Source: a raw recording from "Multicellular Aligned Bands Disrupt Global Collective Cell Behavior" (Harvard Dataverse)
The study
The authors confine primary pig aortic valve interstitial cells to microcontact-printed circular collagen islands, nominally 400 µm across, on polyacrylamide gels of about 20 kPa, and study how the cells behave as a group. The cell type is inferred from the paper, as the files are unlabelled.

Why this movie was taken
It is one of several untreated islands, in standard medium (DMEM, 10% FBS), imaged about daily; other experiments in the archive use time-lapse or calcium depletion. Grey is 10x phase contrast, about 1 µm per pixel (inferred); no fluorescent marker is shown. One panel, four frames: culture day 1 (0.0 h, about 24 h after seeding), day 2 (27.4 h), day 3 (50.8 h) and day 4 (80.1 h). Per the paper, medium was changed every 48 h and a caspase dye (not shown) was added before imaging. The island was relocated and cropped each day, so position, focus and contrast vary, and single cells cannot be followed between frames. Each frame was divided by its smoothed background, then given one fixed contrast.

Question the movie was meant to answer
How, if at all, do the number, shape and arrangement of cells on a confined island differ between culture days?

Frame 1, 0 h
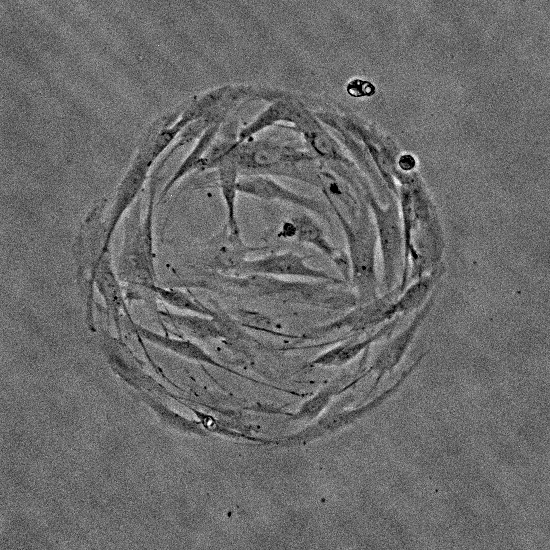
Valve interstitial cells are the fibroblast-like cells that build and maintain the collagen-rich matrix of the aortic valve leaflet. They grip collagen through integrins and pull on it with actomyosin, and in other work stiff substrates, serum and TGF-β push them toward contractile myofibroblasts. Here collagen is printed only as a disc on a gel of about 20 kPa, so the cells can anchor inside the disc but not on the bare gel around it. The series asks how a group held within that boundary changes in number, shape and arrangement as it divides, loses cells and pulls on itself.

About a day after seeding, the cells have attached, spread and polarised into long spindles with tapering processes, but they have not filled the island. Those at the rim bend along it, forming a nearly continuous band, probably because an adhesive edge steers their adhesions and stress fibres. Inside, cells lie at mixed angles, some overlapping, and leave gaps; one extends a thin process inward beside the largest. No spread cells occupy the surrounding gel, so confinement is holding. A few rounded bodies at or beyond the rim could be dividing, dying or unattached cells; one frame cannot say which.

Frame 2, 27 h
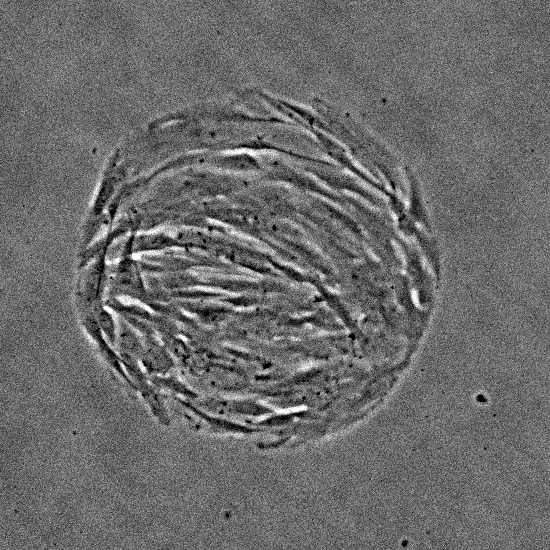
The valve cells have gone from a loose network to a near-continuous, crowded sheet. The large interior gaps are closed, and spindles now lie side by side across most of the disc. Division in serum probably supplied most of the added cover, with spreading and migration into free collagen contributing, but borders are too indistinct for a count and no mitosis is caught.

Crowding has also brought order. Neighbours share a direction over several cell widths, running nearly straight across the middle and lower half, tilted slightly down to the right, and bowing into arcs parallel to the upper and right rim. The gain is greatest in the upper half, where the gaps lay; the lower half was already partly aligned a day earlier. Elongated cells that jostle tend to align, so newcomers probably took the direction of cells already there. Edge-following and one straight direction cannot both hold all round a disc, and the conflict shows near the left rim, where edge-following cells cross others that fan inward and overlap them.

The rim itself still follows the edge as closely as before. The outline is essentially unchanged and the gel outside has no spread cells, so any contractile pull has not visibly detached the sheet.

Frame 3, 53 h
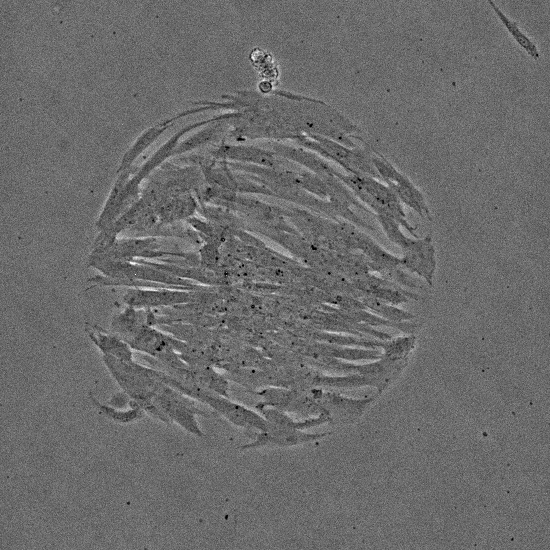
The valve cells keep the tilted left-to-right axis they had a day ago, and now carry it out to the rim as a band of parallel spindles. What has changed most is the edge: arcs persist along the upper flanks, but at mid-left and lower right many cells meet the rim at a steep angle. Mutual alignment therefore seems to outweigh edge guidance there. Contraction could also turn rim cells: in rat fibroblast discs, edge cells went from following the rim to pointing inward between 24 and 48 h, and this needed contractility and cell-cell adhesion (PMC8478414). Upper left of centre, broad cells with jagged borders still interrupt the order.

Slit-like openings separate many neighbours, and cell-free notches indent the left and lower rim. Contractile spindles pulling into bundles could open these, as could retraction or cell loss.

Confinement now leaks a little. Beyond the lower-left rim a crescent-shaped cell lies on what should be bare gel, its middle about 25 µm outside the disc, and one spindle lies well outside; stray collagen or matrix made by the cells could hold them.

A clump of rounded, granular bodies at the upper rim is probably detached or dying cells, but could have settled from elsewhere. Net growth cannot be judged without a count.

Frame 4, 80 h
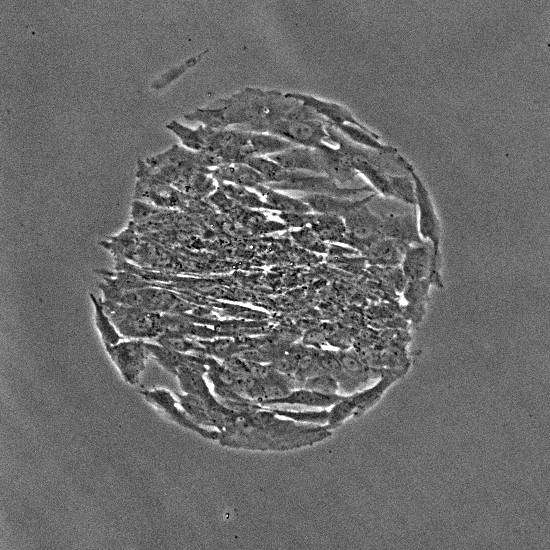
The valve cells appear more tightly packed through the middle of the island, where long spindles have partly given way to shorter, granular cells with bright, sharp borders. Division under confinement probably contributes, with cells thickening or stacking as they run out of collagen and pull on one another. Sharper focus exaggerates the contrast, and no mitosis or reliable count proves growth. Rat fibroblasts confined to similar discs also change from spindles to compact cells by 48 h (PMC8478414).

The shared left-to-right axis still runs through most of the interior, sharpest in the left-centre strands. Toward the lower right, compact cells with visible round nuclei have weakened it.

The rim has been rebuilt unevenly. Long cells now follow the right, lower-left and lower-right edges, so the steep approach at the lower right did not last, while strands at mid-left still end on the rim. Along the upper-left flank the arcs are gone, and the margin lies up to about 30 µm inside the disc's line with pointed tips, suggesting local retraction under tension, or loss of rim cells. A lone spindle lies roughly parallel to that lost edge, about 35 µm beyond the disc; it may be a former rim cell, but its origin was not seen. A small bare gap also opens just inside the lower-left edge. The rounded clump has gone, perhaps washed away during a medium change.

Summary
Valve interstitial cells grip printed collagen and pull on it and probably on each other, so the disc's edge sets where they can spread and how they crowd. At 0 h the spindles had attached and curved along the rim, leaving gaps among mixed-angle cells inside. By 27 h they had closed the gaps and lay beside neighbours along one tilted left-to-right axis, with arcs above, while the rim still followed the edge. At 51 h that axis was unchanged but reached the rim, where many cells met the edge steeply; slits lay between cells, notches indented the left and lower rim, and two cells lay outside. By 80 h the centre held compact, granular cells with sharp borders; the axis persisted through most of the interior but was weak at the lower right. Long cells followed the right and lower rim, while the upper-left margin lay up to about 30 µm inside the disc's line. Division, spreading and migration probably filled the disc, and contraction or cell loss probably reshaped its edge. The movie shows none of these processes directly, and most of the outline stayed within the original disc.

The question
The movie answers this partly. Arrangement differs most clearly, in two steps: the interior aligns between 0 and 27 h and then keeps its direction, whereas the rim holds its edge-following until 27 h and loses part of it by 51 h. Shape also differs, from well-spread spindles at 0 h to many shorter, compact cells at 80 h, although focus exaggerates this. Cell number probably rises, judging by closed gaps at 27 h and packing at 80 h, but overlap and faint borders prevent a count, and no division is seen. Two other untreated islands imaged for four days repeat both steps through day 3, so the order of events is not peculiar to this one. Their day 4 differs: one looks like this island, with compact cells and notches, while the other has drawn into a narrow bridge. Daily images still cannot separate growth from loss and replacement.

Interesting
1. By 80 h the margin is set in mainly where cells end on the rim, and smooth where cells run along it; two sister islands are also notched near the ends of their alignment axis. The link is looser at 51 h, when the steep lower-right rim was still mostly covered. Aligned cells may concentrate pull at their tips, or losing rim cells may simply expose the tips behind them. In smooth muscle sheets, contractile forces can open holes (PMC10008632). I am moderately sure of the pattern, less of the cause. Traction microscopy, with and without blebbistatin, could test it.

2. Compact cells with visible round nuclei appear toward the lower right at 80 h, where spindle order weakens. Crowding may shorten or stack cells and disrupt alignment. I am fairly sure of the shapes, but unsure about stacking. Confocal sections with nuclear, actin and EdU labels would separate packing, layering and division.

3. Elongated cells lie outside the island from 51 h: a far spindle and a crescent just beyond the lower-left rim at 51 h, and a spindle beside the receded upper-left flank at 80 h. They may hold stray collagen or matrix made by cells. I am confident they are cells, but not that any came from this island. Collagen and fibronectin staining plus time-lapse would show what they grip and where they originate.

